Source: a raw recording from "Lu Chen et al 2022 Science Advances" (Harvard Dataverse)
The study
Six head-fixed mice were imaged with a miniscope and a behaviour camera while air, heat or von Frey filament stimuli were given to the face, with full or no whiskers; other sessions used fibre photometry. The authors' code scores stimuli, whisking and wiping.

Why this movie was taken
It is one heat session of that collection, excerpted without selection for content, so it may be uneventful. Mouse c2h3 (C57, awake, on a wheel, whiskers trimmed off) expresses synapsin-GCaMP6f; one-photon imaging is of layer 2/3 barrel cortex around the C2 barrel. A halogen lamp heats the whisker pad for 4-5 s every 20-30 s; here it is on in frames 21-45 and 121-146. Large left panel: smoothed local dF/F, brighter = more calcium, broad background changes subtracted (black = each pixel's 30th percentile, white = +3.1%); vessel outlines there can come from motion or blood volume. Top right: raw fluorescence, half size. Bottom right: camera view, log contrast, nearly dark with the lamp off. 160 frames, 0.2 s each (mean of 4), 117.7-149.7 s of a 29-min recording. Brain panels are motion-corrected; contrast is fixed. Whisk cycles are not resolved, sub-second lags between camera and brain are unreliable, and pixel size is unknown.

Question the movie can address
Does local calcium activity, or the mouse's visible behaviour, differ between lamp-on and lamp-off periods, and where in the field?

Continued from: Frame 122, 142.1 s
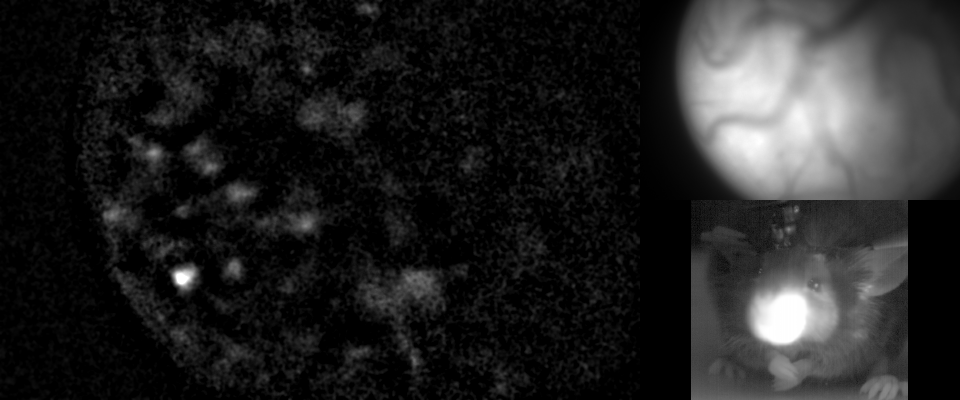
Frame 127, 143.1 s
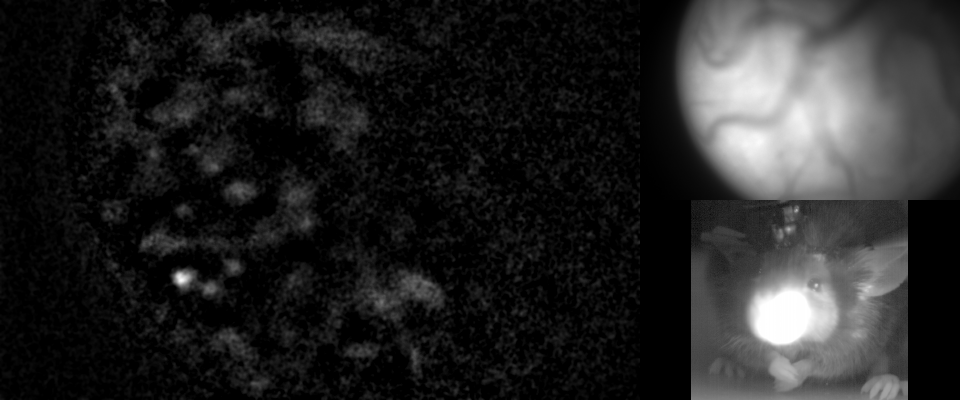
The mouse still does not wipe about 1.5 s into the second heating period, whereas by this point in the first trial its paws were already cycling over the snout. Its forepaws stay clasped beneath the chin under full light, and the animal is as still as at any time in the recording so far. Heat has therefore not yet driven a stroke. In both trials the paws were at rest just before the light, so the different outcome cannot be put down to a bout already in progress in the first one; chance, habituation or having just finished a bout could explain it.

The cortex shows no broad recruitment of compact sources either. The group below the upper curved vessel and the mid-field source fade, as expected if their firing tapers. The neuron or tight cluster near the window edge stays bright but its saturated core shrinks, and a small neighbour emerges at 143.1 s, too recent to call a burst. Instead, diffuse signal spreads over the upper field and a band grows along the large curved vessel. Weak neuropil calcium is possible, but falling blood volume after the bout or slight brain movement fits the vessel-following shape better.

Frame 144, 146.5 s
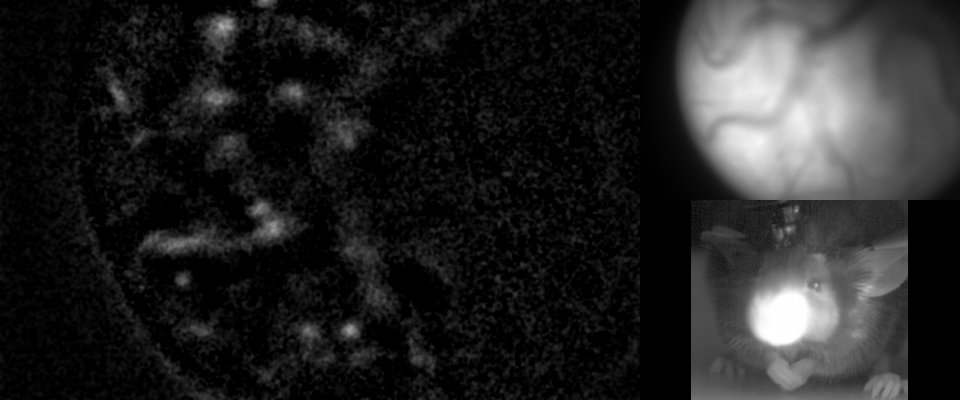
The mouse sits through nearly five seconds of heating without a visible stroke: its forepaws stay clasped beneath the chin, with only a small change of grip around 143.9-144.3 s. This lamp level therefore does not reliably trigger wiping.

The cortex produces one brief, scattered burst at that moment. At 144.3-144.5 s sources at the top of the field, near the window edge and beyond the central vessels jump up together within two steps, then decay over about a second, as GCaMP6f does after a short run of spikes. The coincidence with the shift of grip points to movement or arousal; delayed heat input about 2.5 s into the stimulus is also possible. Sparse turnover follows: the source near the window edge fades, while a compact one above the lower vessel and another low in the field emerge around 144.5-144.7 s, peak at about 145.3 s and decline over the next second. Three spots in the upper field then stand out by 146.5 s. Similar bursts occurred in the dark.

The vessels brighten and look shallower in the raw image, as they did during dark rest, and opposite to wiping. Vascular signal may thus follow behavioural state more than the lamp, although rim changes keep brain movement in play and make the lobe at the vessel's end uncertain.

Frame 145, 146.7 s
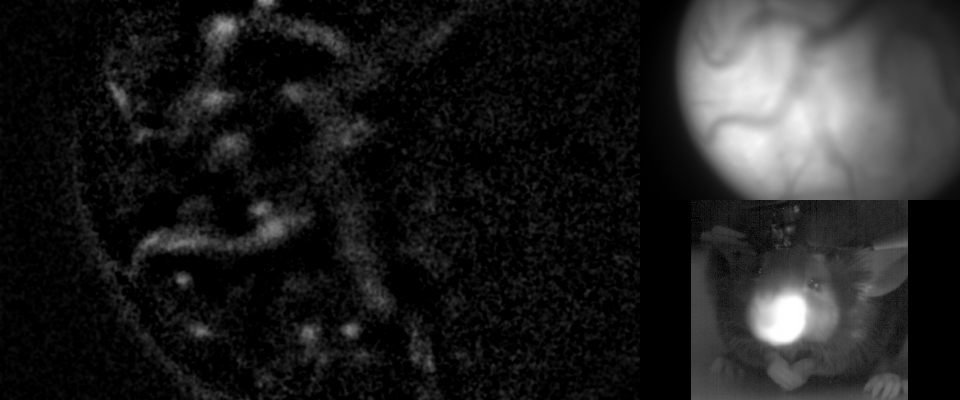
The mouse reaches the end of the second heating period still not wiping. Light on the snout and the surrounding fur dims in this 0.2 s step, at about the scored lamp-off, while the forepaws stay clasped beneath the chin. As in the first trial, the skin should stay warm for a while, so a late stroke is still possible.

The cortex shows no clear off-response in its compact sources. Most spots, in the upper field and low near the vessels, hold, and one in the upper field dims, too briefly to separate GCaMP6f decay from fluctuation.

The larger change is along the vessels: the lower, upper and central ones all brighten into longer bands. The uncertain lobe now merges into the lower band, so whether it is a cell or vascular cannot be settled, though a small round spot beside it stays distinct. The raw image shows the vessels near their shallowest since the recording began, so a low blood volume in the still animal is a good candidate, to which a slight brain or focus shift at the window rim, or falling neuropil calcium, may add.

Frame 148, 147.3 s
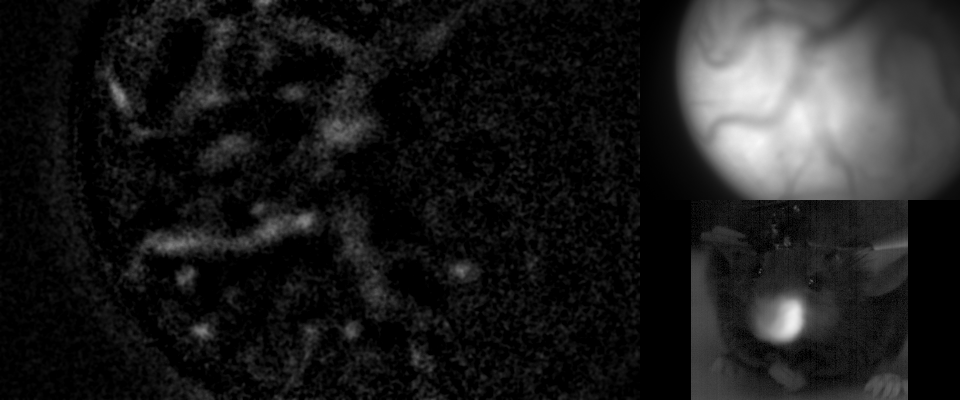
One neuron, or tight cluster, probably fires shortly after lamp-off while much of the earlier upper-field activity subsides. A compact source on the far side of the central vessels, well away from the others, is absent at 146.9 s, clear at 147.1 s and still bright at 147.3 s, a fast rise and hold that fits a GCaMP6f burst. It lies where the isolated source's partner flashed around 121.7-123 s and where another source flashed briefly at 144.3 s, so it is probably the same cell firing again. Residual skin warmth could contribute, but one burst at a site that also fires at other times is no evidence of an off-response.

The uppermost spot fades over the same steps, and one low in the field weakens, as expected if firing has slowed. A mid-field patch strengthens steadily, but it is diffuse and close to vessels. The lower vessel band persists while the window's rim turns from a bright line into a dark one, so brain movement remains a possible contributor to both.

The mouse keeps its forepaws beneath its chin as the light dwindles, with no late wipe so far.

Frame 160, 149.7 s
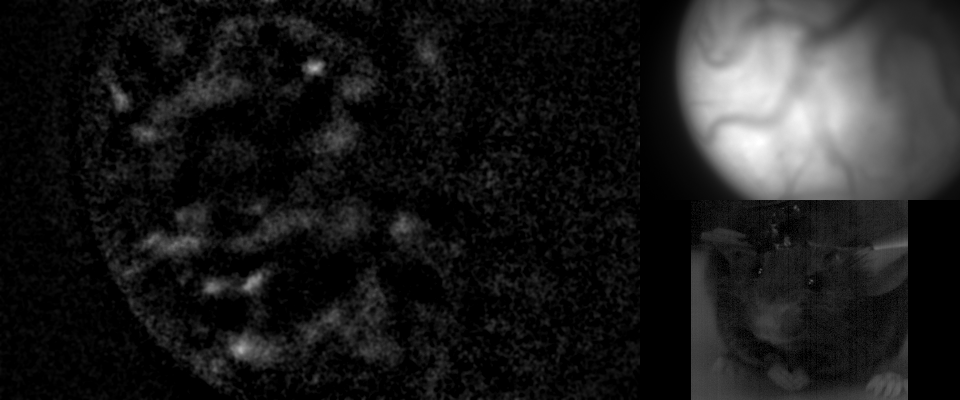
One neuron or tight cluster just below the lower vessel fires strongly about 1.3 s after lamp-off, the largest compact event of this late period. It is absent at 147.7 s, bright by 148.1 s, near the display ceiling at 148.5-148.9 s and fading by 149.3 s, which fits a short run of spikes followed by GCaMP6f decay. A fainter neighbour that first looked like its shoulder separates as it dims, so probably a second cell. The isolated source beyond the central vessels had faded to about half by 147.7 s, as a single short burst would. New spots low and high in the field by 149.7 s continue the turnover.

The curved vessel band strengthens and weakens with the rim, again suggesting brain movement.

The mouse only adjusts its clasped paws and never wipes. Across the excerpt, neither compact firing nor wiping consistently follows the lamp: wiping accompanied one heating and a dark period, and compact activity was highest when heating and wiping coincided. A weak or delayed heat response cannot be excluded from two trials.

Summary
Layer 2/3 neurons of the barrel cortex reported spiking through GCaMP6f while the mouse could feel lamp heat and its own paws. From other work, both kinds of facial input travel through trigeminal, brainstem and thalamic pathways. Scattered cells or tight clusters were already active in the dark at 117.7 s, then quietened while the paws rested. Wiping began at 121.5 s, in the same 0.2 s as the first lamp light, and continued through the first heating, to about 126.7 s. One isolated source brightened first, then a changing set followed, strongest at about 124.1 s with a second wave near 126 s. After a short pause wiping outlasted the light, and the paws settled by 129.8 s, yet distinct sources remained at 130.8 s.

After a quieter rest, a dark two-pawed bout at about 136.2-139.8 s brought back widespread activity at a little over half the first peak. The second heating, about 141.6-146.7 s, began with the paws clasped. No wipe was visible, and the cortex showed only sparse bursts, including a brief scattered one with a change of grip at 144.3-144.5 s. Another strong burst followed in the dark at 148.1-148.9 s. Local activity was therefore ongoing, with broader recruitment during wiping.

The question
The movie answers this partly. Neither compact calcium activity nor wiping differed consistently between lamp-on and lamp-off. The first heating had wiping and the strongest recruitment (124.1 s); the dark bout had wiping with weaker recruitment by a largely different set (139.2 s); the second heating had no wiping, and compact activity below that of the two seconds before it. Sites strong in one heating were mostly not strong in the other, although a site above the lower vessel was bright late in both (126.4 and 145.3 s), from the same or a neighbouring cell. Compact sources lay mainly where raw fluorescence was strongest, so the sparse opposite side may reflect weak expression or poor focus. The isolated source of the first heating sits where a fainter spot was active at 117.7 s, and its latest rise began as the light appeared, too early for warmed skin. Because the dark bout was weaker, an added heat drive in the first heating is not excluded. In four of five other recordings from the same dataset compact activity was higher 2-5 s into both lamp periods than just before, so a delayed heat- or movement-related rise is plausible and this excerpt's second trial may be atypical. In one study, noxious heat of the whisker pad did not raise layer 2/3 multiunit firing in the barrel field, which preferred touch, while the surrounding dysgranular zone responded (PMC9243138). Two trials cannot settle this, and whisking cannot be judged here.

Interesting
1. Vessels darkened with bright flanks during wiping (124, 139 s) and brightened during quiet periods (134.6, 146.5 s). In the raw image the main vessels became both darker and a few per cent wider a little over a second after lit wiping began, which fits dilation; body and face movements are known to dilate cortical vessels (PMC8802326). Confidence is fairly high for the association and moderate for the cause, because the rim also changed. A calcium-independent reference channel with pupil and wheel recordings would test it.

2. Different sources led the two wiping periods and replaced one another over seconds. Neurons might represent different strokes or contact sites, or simply vary spontaneously. Confidence in turnover is fairly high; confidence in stroke tuning is low. Extracting cells across the full recording, aligning them to paw contacts and comparing shuffled times would separate these.

3. Similar heating coincided with wiping once but not again. The first lift followed nearly four seconds of stillness and came with the first light, so it was neither a bout already under way nor likely a response to warmed skin; the light, an accompanying cue, anticipation or chance could explain it, and the second trial followed a bout that had just ended. Confidence is low with two trials. Skin thermometry, randomised heating and matched cool-light controls would test this.

